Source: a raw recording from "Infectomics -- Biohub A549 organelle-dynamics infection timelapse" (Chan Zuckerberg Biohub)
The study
The archive images live A549 human lung adenocarcinoma cells carrying fluorescent reporters, in 3D over time on a combined label-free and light-sheet microscope, with or without flavivirus infection. This experiment has uninfected fields (well A2) and dengue virus fields (MOI 5, five other wells).

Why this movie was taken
It is one of nine uninfected control fields, with no virus or vehicle added; fields of one well can overlap. Left panel: light-sheet fluorescence, green = SEC61B (endoplasmic reticulum), magenta = pAL40 (viral infection reporter). From general knowledge, not the record, flavivirus sensors of this kind are anchored in the endoplasmic reticulum and move into the nucleus when cut by the viral protease. Right panel: label-free phase of the same field, one plane. 67 frames, 30 min apart, from 3 h to 36 h after the other wells were infected (taking the archive's 'hours post perturbation' as the first frame); 0.227 µm per pixel. The fluorescence is a projection that may not span the whole cell depth, shown with fixed contrast and gamma 0.7; the brightest parts can saturate. Bleaching, drift and focus are uncorrected. The field was not chosen for what it shows.

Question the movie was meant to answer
Without virus, how do the cells, the endoplasmic reticulum marker and the reporter look and behave over this period, as a baseline for the infected wells?

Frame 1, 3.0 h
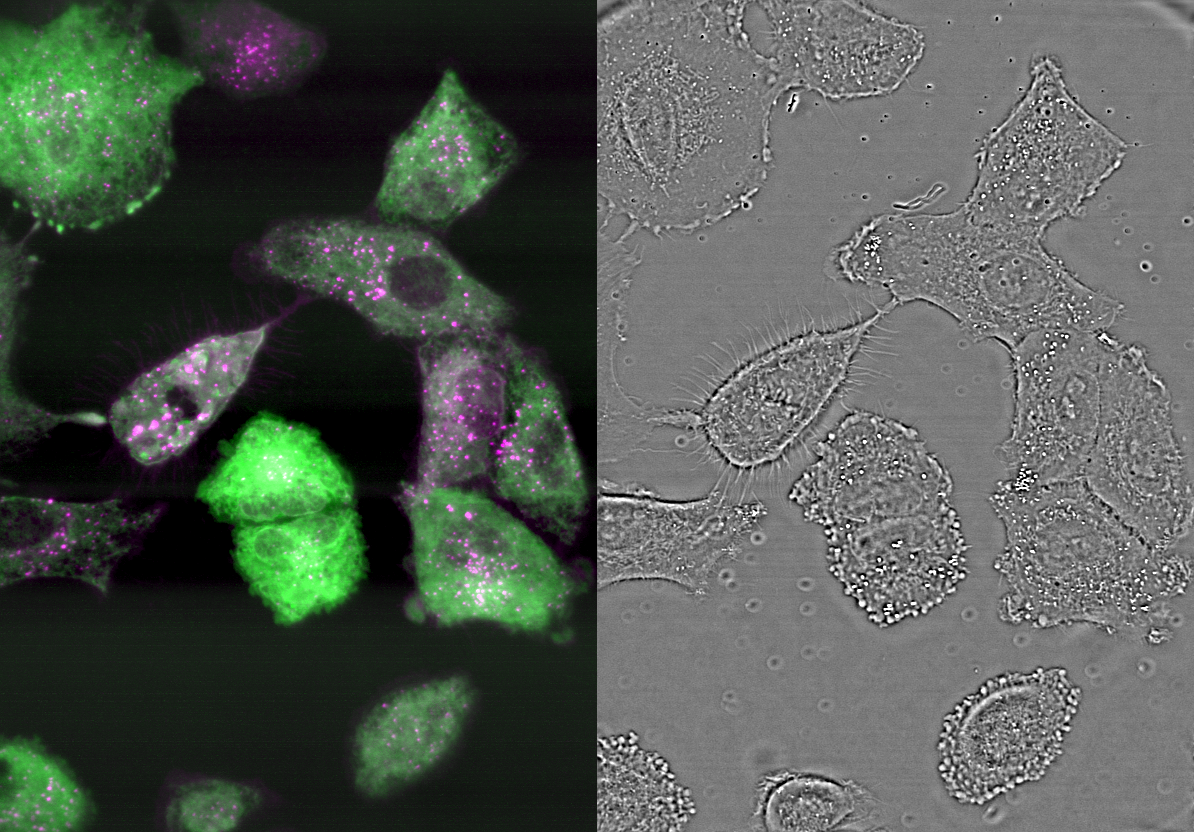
These A549 cells, derived from human alveolar epithelium, are uninfected and growing sparsely enough to spread, crawl and divide. SEC61B is a subunit of the ER translocon, the channel through which new secretory and membrane proteins, and in infected cells the dengue polyprotein, enter the ER. It marks a network running from the nuclear envelope toward the cell edge. The pAL40 sensor should stay out of nuclei unless a viral protease cuts it, so this well shows how it behaves uncut.

At this point the sensor looks uncleaved. pAL40 is brightest in cytoplasmic puncta, often clustered beside the nucleus, but most of its signal is a dimmer cytoplasmic fill with some nuclear rims, as expected if it is anchored in the ER. The puncta are probably endosomes or lysosomes holding undegraded fluorescent protein, though no organelle marker confirms this. Nuclei are dimmer than cytoplasm but not empty: the elongated central cell's nucleus has a little over half the pAL40 signal of the cytoplasm around it.

The tapered cell is probably in mitosis. It has drawn in its margins, leaving retraction fibres, and its ER has a dark gap where condensed chromosomes would exclude it. Faint pAL40 along the fibres suggests some reaches the plasma membrane.

SEC61B level varies widely between cells, probably through uneven transgene expression, so brightness alone cannot indicate ER stress or expansion. The brightest two cells, pressed together along a straight border, may be recent sisters. Their knobbly margins show that surface blebbing occurs without virus.

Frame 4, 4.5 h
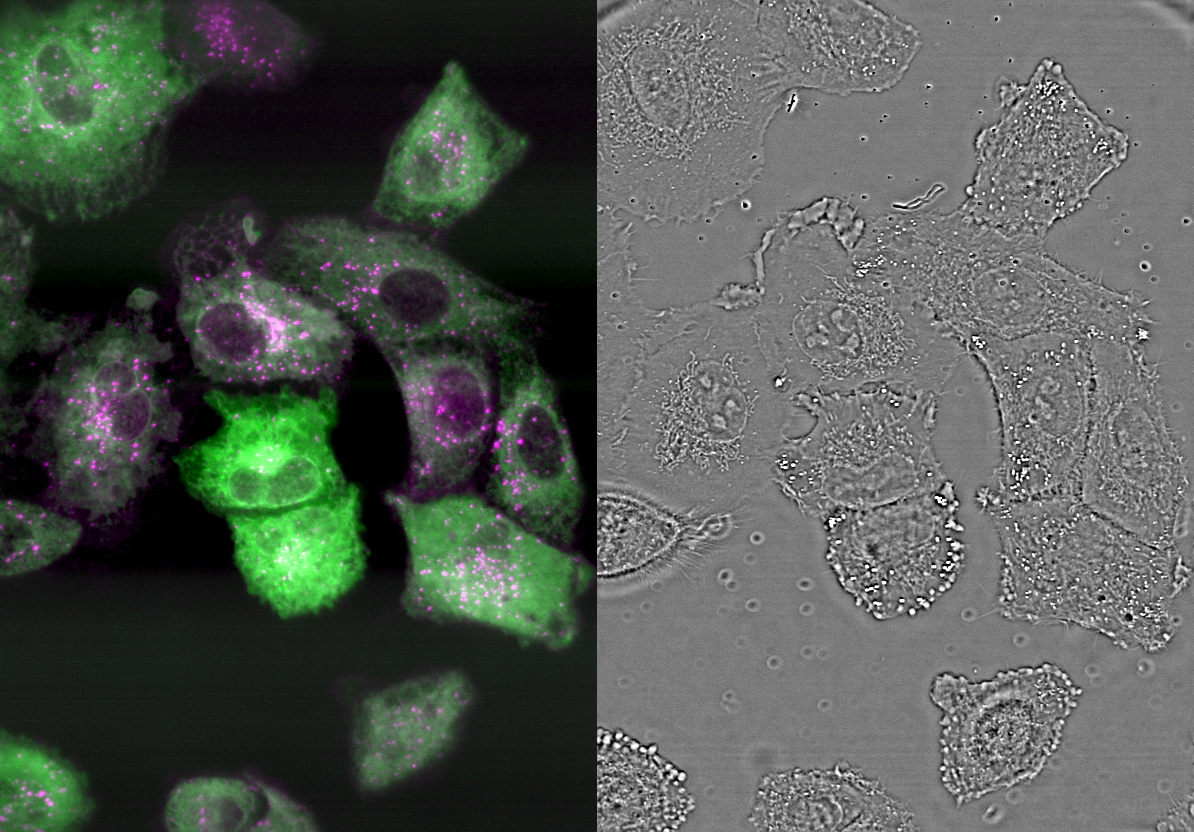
The tapered cell has divided, confirming that its retraction fibres and dark ER gap at 3.0 h belonged to mitotic rounding, with condensed chromosomes excluding the ER. By 3.5 h two daughters stand in its place, each with pAL40 puncta clustered beside the nucleus, so both inherited these compartments. A second cell, rounded at the lower edge of the field at 3.0 h, is likewise two respreading cells by 3.5 to 4.0 h. By 4.5 h SEC61B outlines the first pair's nuclear envelopes, phase shows nucleoli, and both have flattened. The upper daughter extends a ruffled lamella, probably actin-driven, into which the ER spreads as a thin polygonal network. pAL40 traces the same network and the nuclear rim, so the uncut sensor lies in the ER as well as in puncta.

The cell below and to the left, at the field's edge, drew in abruptly after 4.0 h, leaving similar fibres; it may be entering mitosis.

The daughters and a neighbour to their right carry a faint diffuse pAL40 haze in their nuclei. Without virus, this could be free or leaked fluorophore, or cytoplasm overlying the nucleus in projection, so weak nuclear signal alone cannot indicate infection.

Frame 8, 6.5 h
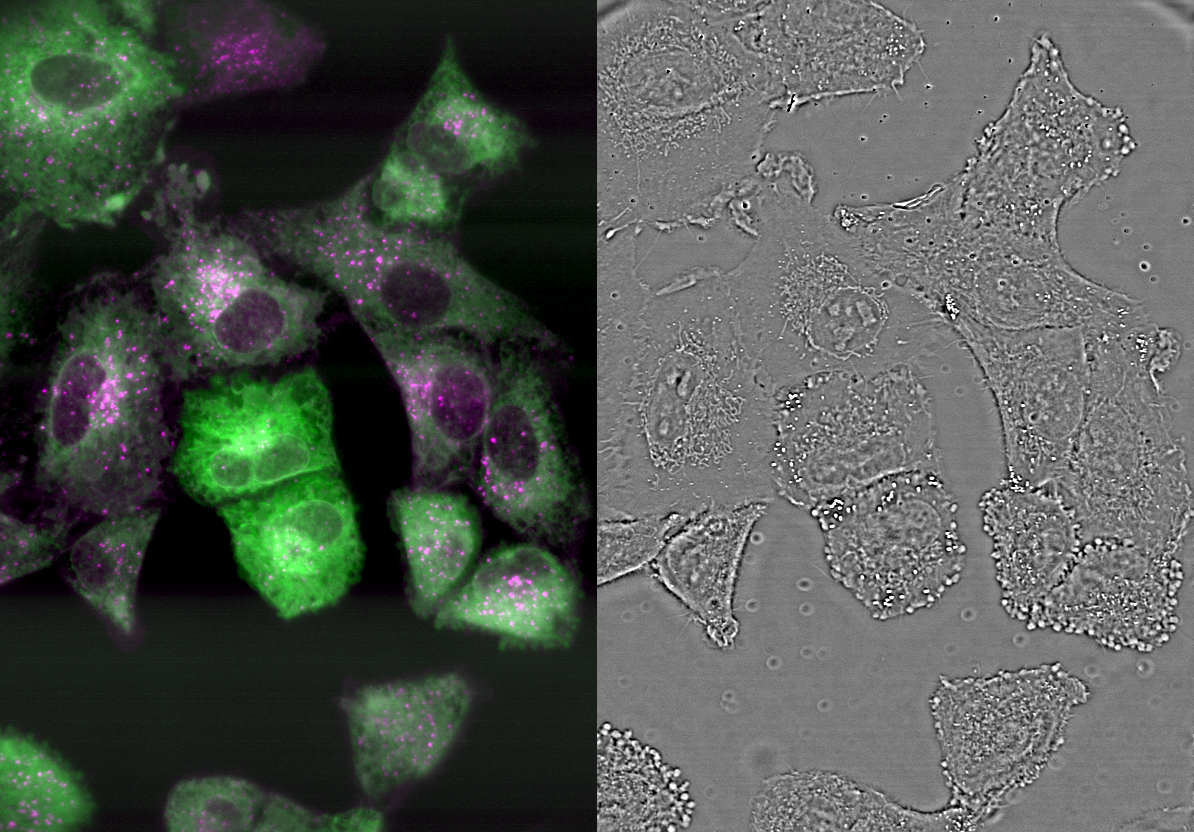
The uninfected culture keeps cycling: three more cells divide in two hours. The left-edge cell suspected earlier was indeed in mitosis, and its daughters are flattening by 5.5 h. The broad cell at lower right is rounded at 5.0 h, with a hole in its ER where condensed chromosomes probably lie; by 5.5 h it is two cells. The upper-right cell narrows at 5.5 h, leaving retraction fibres, and is two by 6.0 h. Rounding, separation and respreading thus take about an hour, and pAL40 puncta pass to both daughters in each pair that can be followed clearly. The new daughters at lower right spread with heavily blebbed margins, probably from cortical contractility as adhesions re-form.

In the first pair, the upper daughter's nucleus is indented around the puncta cluster at 5.0 h, then oval, consistent with organelles gathered at the centrosome.

Faint nuclear pAL40 persists within sharp SEC61B outlines, including in the elongated central cell, favouring a real nuclear pool over overlying cytoplasm. The brightest pair's upper cell stays binucleate or deeply lobed.

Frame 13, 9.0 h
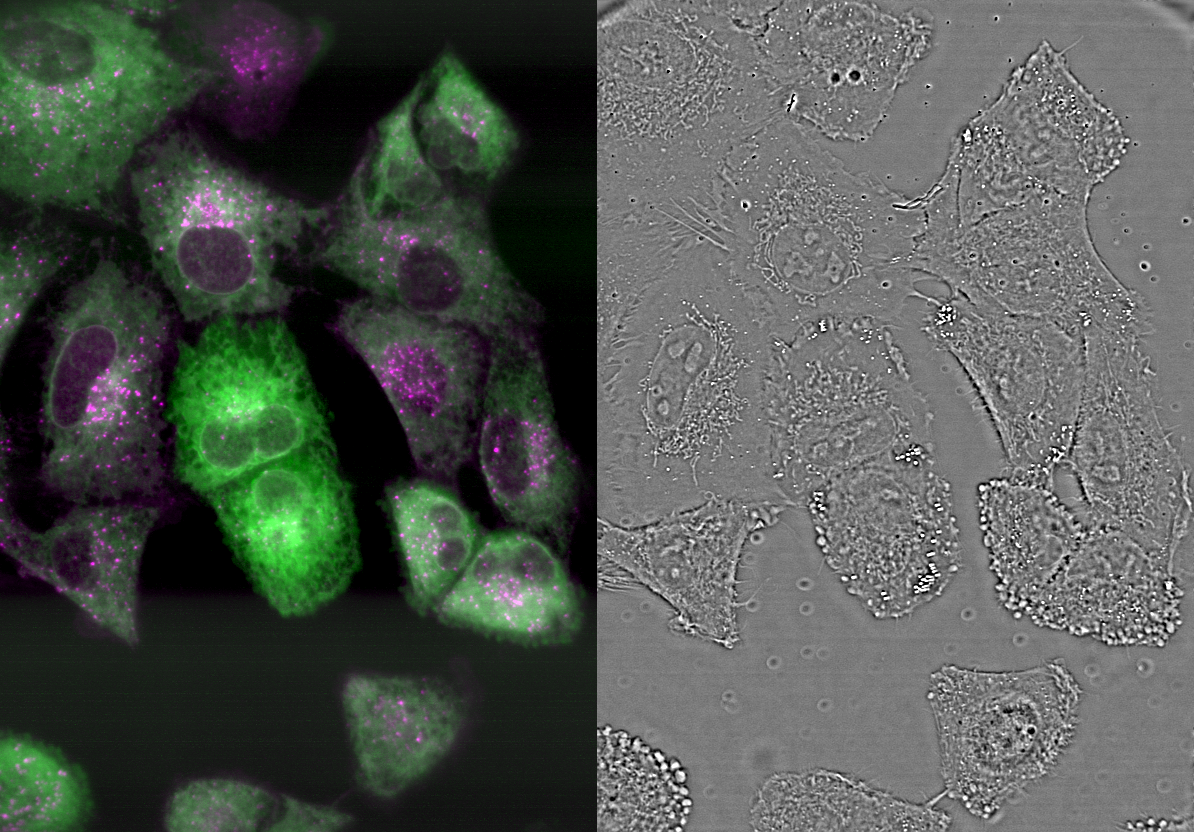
No further cell visibly divides, and the recent daughters settle into interphase. The first pair keeps spreading, and its upper daughter's nucleus becomes smooth and larger, as expected after mitosis. Where that daughter's front meets the large SEC61B-rich neighbour, the ruffles seen in phase fade by about 8 h, probably because contact damps actin-driven protrusion.

The cell on the right beneath the elongated one gives a useful baseline warning. At 6.5 h its nucleus was clearly outlined, but by 9.0 h pAL40 puncta crowd over it. The signal is grainy, not a smooth nuclear fill, so it probably comes from organelles lying above or below the nucleus in projection rather than cleaved sensor.

The brightest pair's upper cell shows one continuous SEC61B outline at 8.5 h, between views of two lobes, favouring a single deeply lobed nucleus over two.

The lower-right daughters still bleb over three hours after dividing, so post-mitotic respreading alone no longer explains it; sustained contractility or weak adhesion may contribute.

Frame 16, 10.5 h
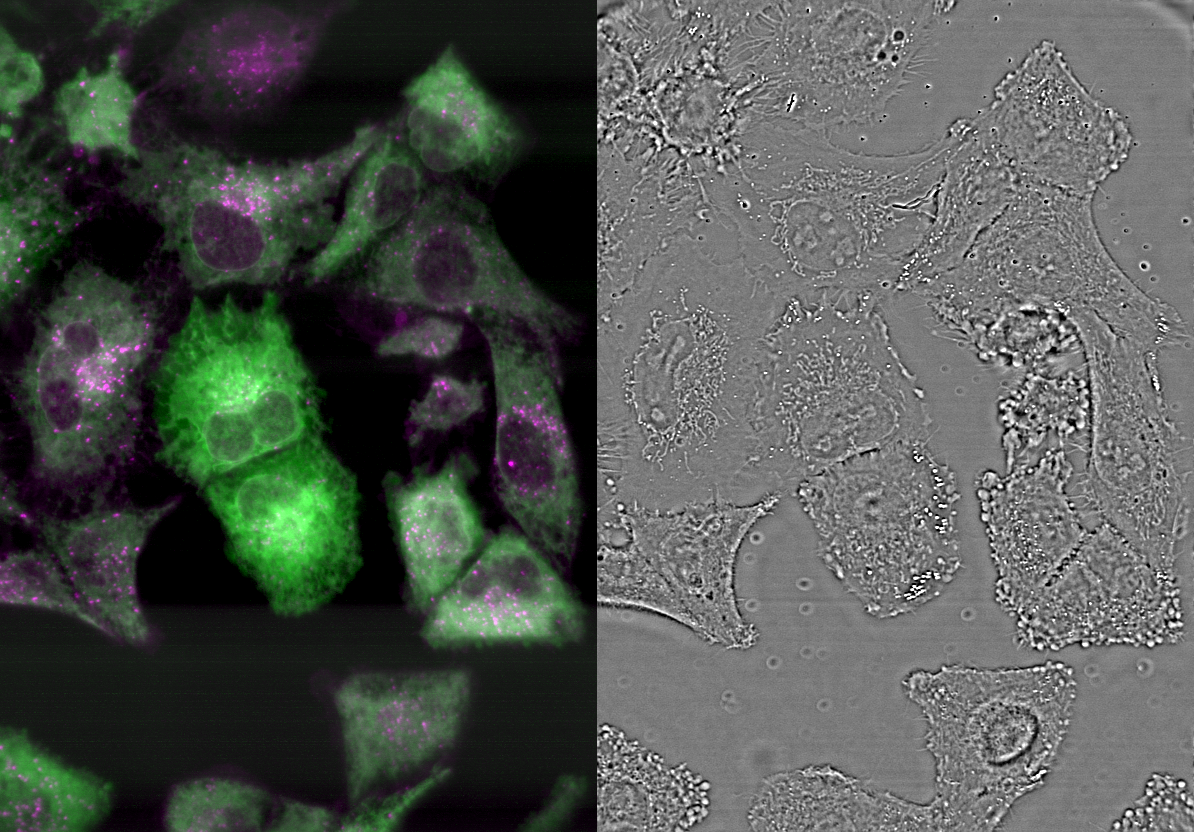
Two more uninfected cells divide after the pause noted at 9.0 h. The large SEC61B-rich cell at upper left is flat with an outlined nucleus at 9.5 h and rounded at 10.0 h, its retraction fibres radiating from a smooth margin. By 10.5 h two compact cells occupy its place. The cell on the right whose nucleus was crowded with pAL40 puncta draws in at 10.0 h and becomes two vigorously blebbing daughters, both with puncta. That crowding may therefore have been premitotic organelle rearrangement, further weakening any reading of it as sensor cleavage.

Mitotic rounding frees space, and the first pair's upper daughter spreads ER-filled cytoplasm toward it. This daughter also extends a long arm toward the upper-right cells, probably by actin-driven crawling.

In the cell left of the brightest pair, the nucleus looks indented at 9.5 h, smoother at 10.0 h, then two-lobed at 10.5 h. Because the cell stays flat, nuclear folding or overlying ER and puncta is likelier than division.

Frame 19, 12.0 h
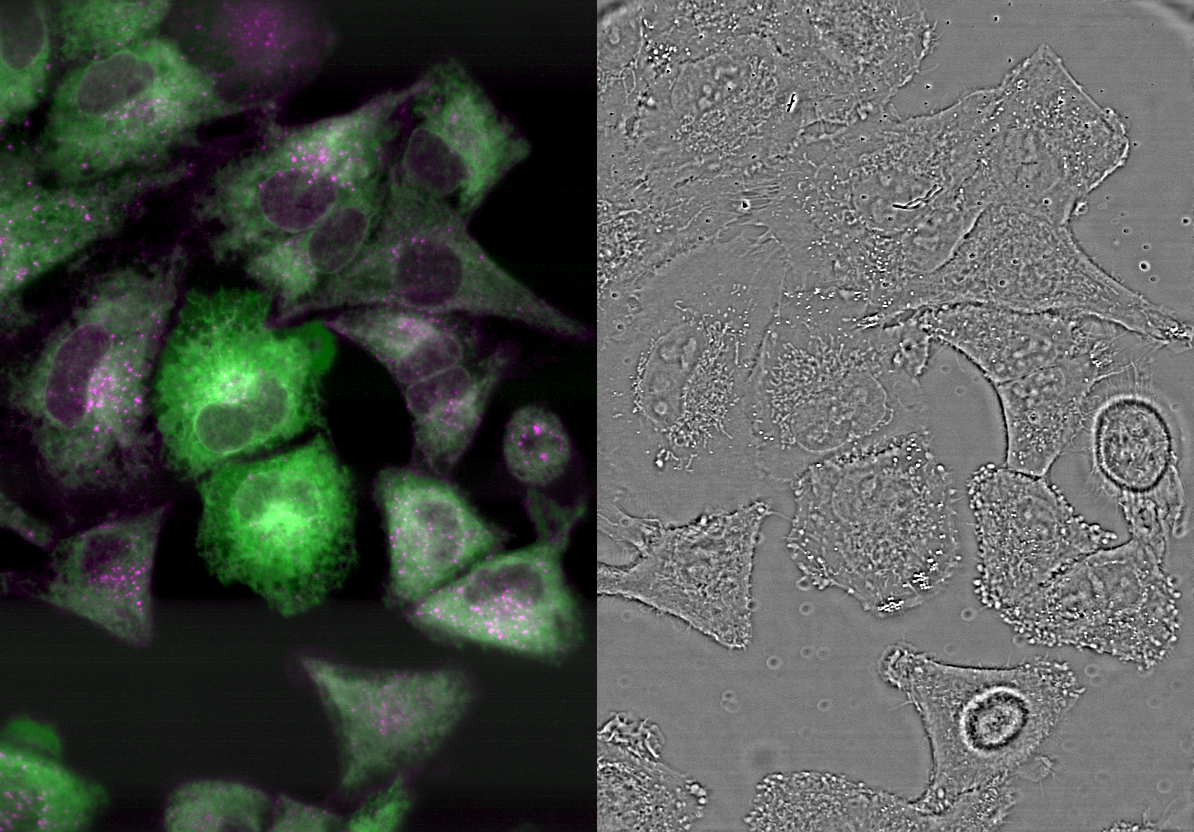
The uninfected cells divided at 10.5 h return to interphase while another enters mitosis. Both pairs flatten by 11.0 h. The right-hand daughters' vigorous blebbing subsides to small marginal blebs by 11.0 h and is nearly gone by 11.5 h, so the lower-right pair's persistent blebbing is not a general consequence of division. By 12.0 h SEC61B outlines their closely apposed nuclei, which already hold the weak pAL40 haze, without cleaved-sensor brightness.

The tall cell along the right edge is flat at 11.5 h, its pAL40 puncta ringing the nucleus, and round at 12.0 h with trailing retraction fibres. In other human cells the Golgi similarly spreads around the nucleus before mitosis (PMC7290758), so the ring may mark late interphase. Its puncta now form a few bright clumps, probably organelles gathered by rounding and perhaps by spindle poles.

The first pair's upper daughter withdraws its leftward sheet and migrates toward the narrow neighbour until their nuclei nearly touch, perhaps redirected as the upper-left daughters respread.

Left of the brightest pair, the two-lobed nucleus becomes oval without division, supporting reversible folding or overlap. The brightest pair's shared border begins to open, perhaps through weakening adhesion. In the triangular left-edge cell a cluster of round vesicles appears in phase at 11.5 h and is gone at 12.0 h.

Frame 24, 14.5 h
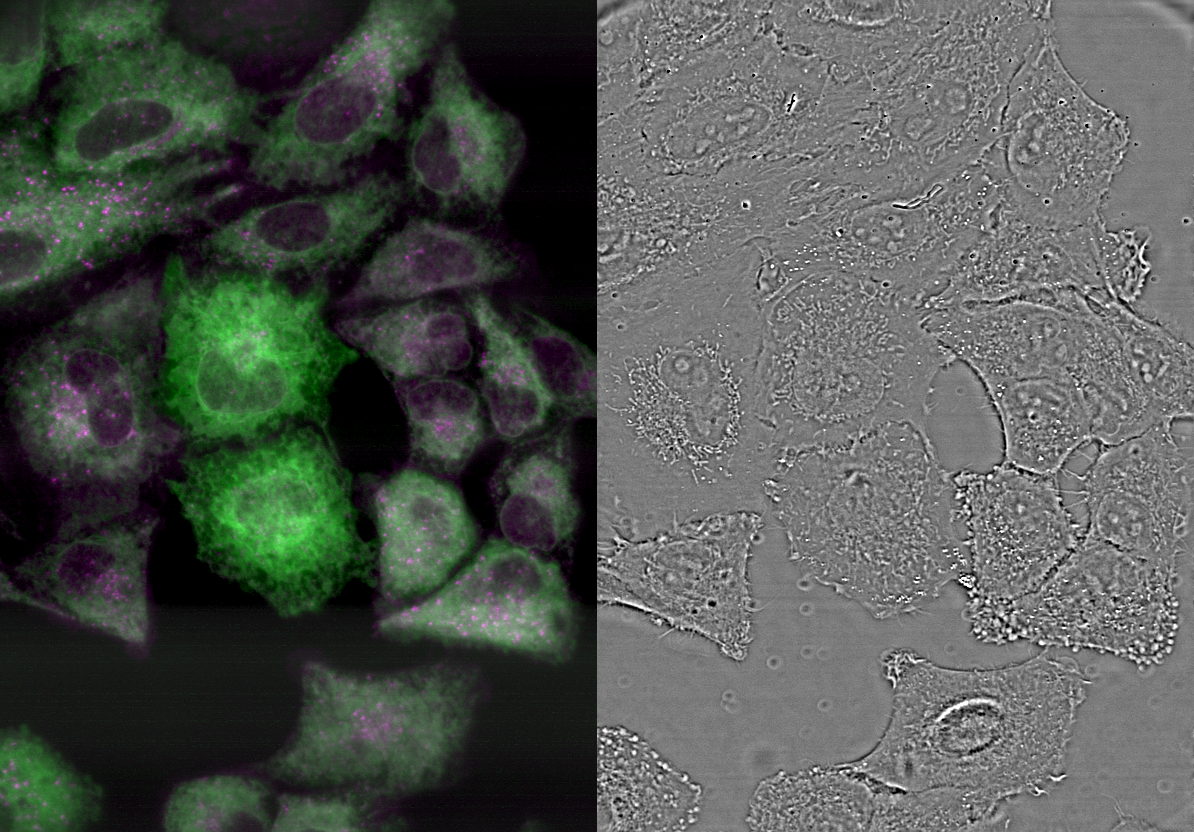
Two more uninfected cells divide, keeping to the culture's rapid mitotic rhythm. The rounded right-edge cell is already two by 12.5 h, both daughters carrying pAL40 puncta. The elongated central cell, flat at 12.0 h, is rounded at 12.5 h with a gap in its ER where the chromosomes probably lie, is two cells by 13.0 h, and has SEC61B-outlined nuclei by 13.5 h.

This second division is informative for the sensor: its mother nucleus held weak pAL40 haze, and the haze returns in the daughter nuclei as their envelopes re-form. That suits a small diffusible pool re-entering or being trapped in nuclei without viral protease, though overlying cytoplasm could contribute.

The two upper-central cells whose nuclei nearly touched separate after 13.5 h. The upper one moves away with its puncta mostly ahead of the nucleus, perhaps through contact repulsion.

The brightest pair's upper nucleus becomes more compact within one outline, further supporting a lobed nucleus. Left of it, the neighbour's nucleus indents again beside clustered puncta, without division.

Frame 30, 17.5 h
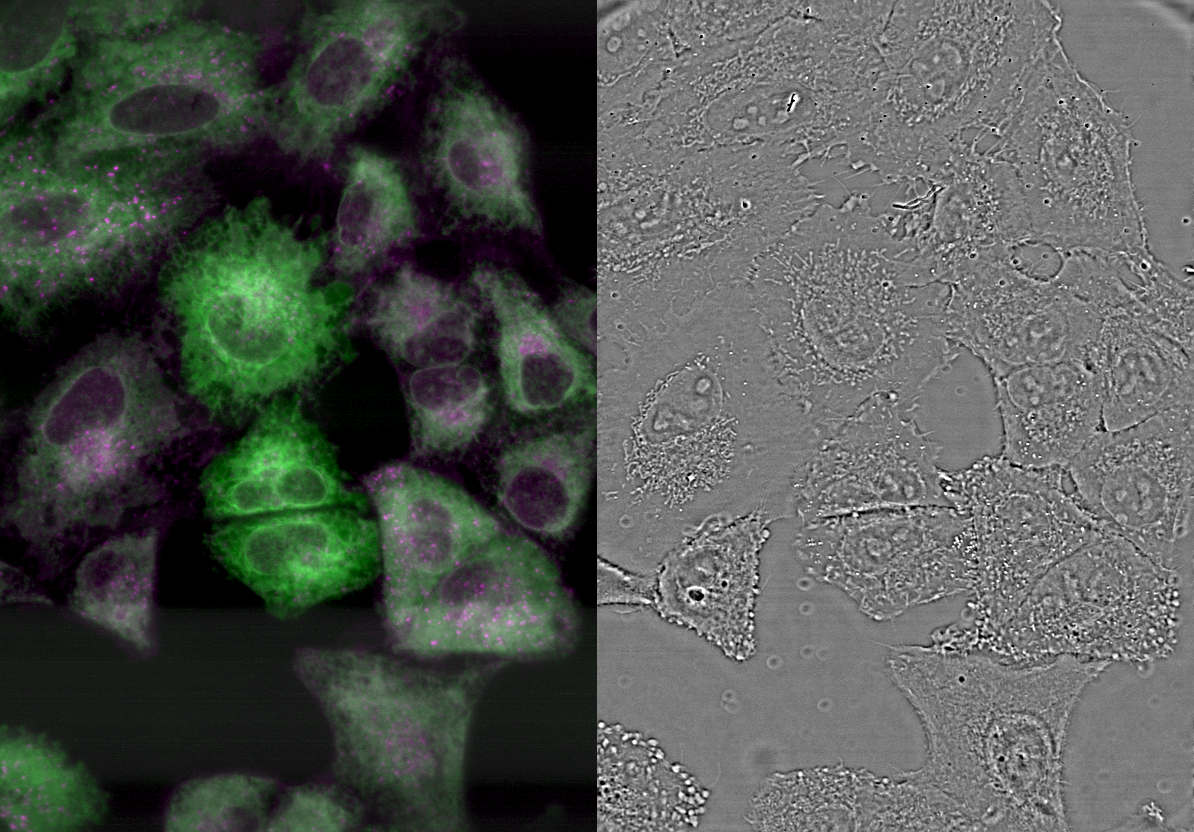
The lower SEC61B-rich cell divides, showing how completely the ER reorganises without virus. It is flat with an outlined nucleus at 15.5 h and a smooth ball with patchy ER and retraction fibres at 16.0 h. By 16.5 h it is two cells meeting along a straight border, supporting the earlier guess that the original bright pair were sisters. By 17.0 h SEC61B outlines new nuclei, but the upper daughter has two rounded compartments, still present at 17.5 h. Uneven chromosome segregation or incomplete merging of the re-forming nucleus could explain this; a deep lobe, as in the neighbouring presumed sister, is also possible.

The left-edge triangular cell, which already held vesicles at 11.5 h and from 12.5 to 14.0 h, refills with larger ones from 15.5 h, with one prominent at 17.5 h. These are probably macropinosomes or swollen endosomes, so vacuoles alone do not indicate infection.

The narrow upper-central cell abruptly draws in after 17.0 h with its nuclear envelope intact, through tail release or early mitotic retraction. pAL40 puncta are now fewer and dimmer than at the start, leaving mainly diffuse and reticular cytoplasmic signal with a weak nuclear haze.

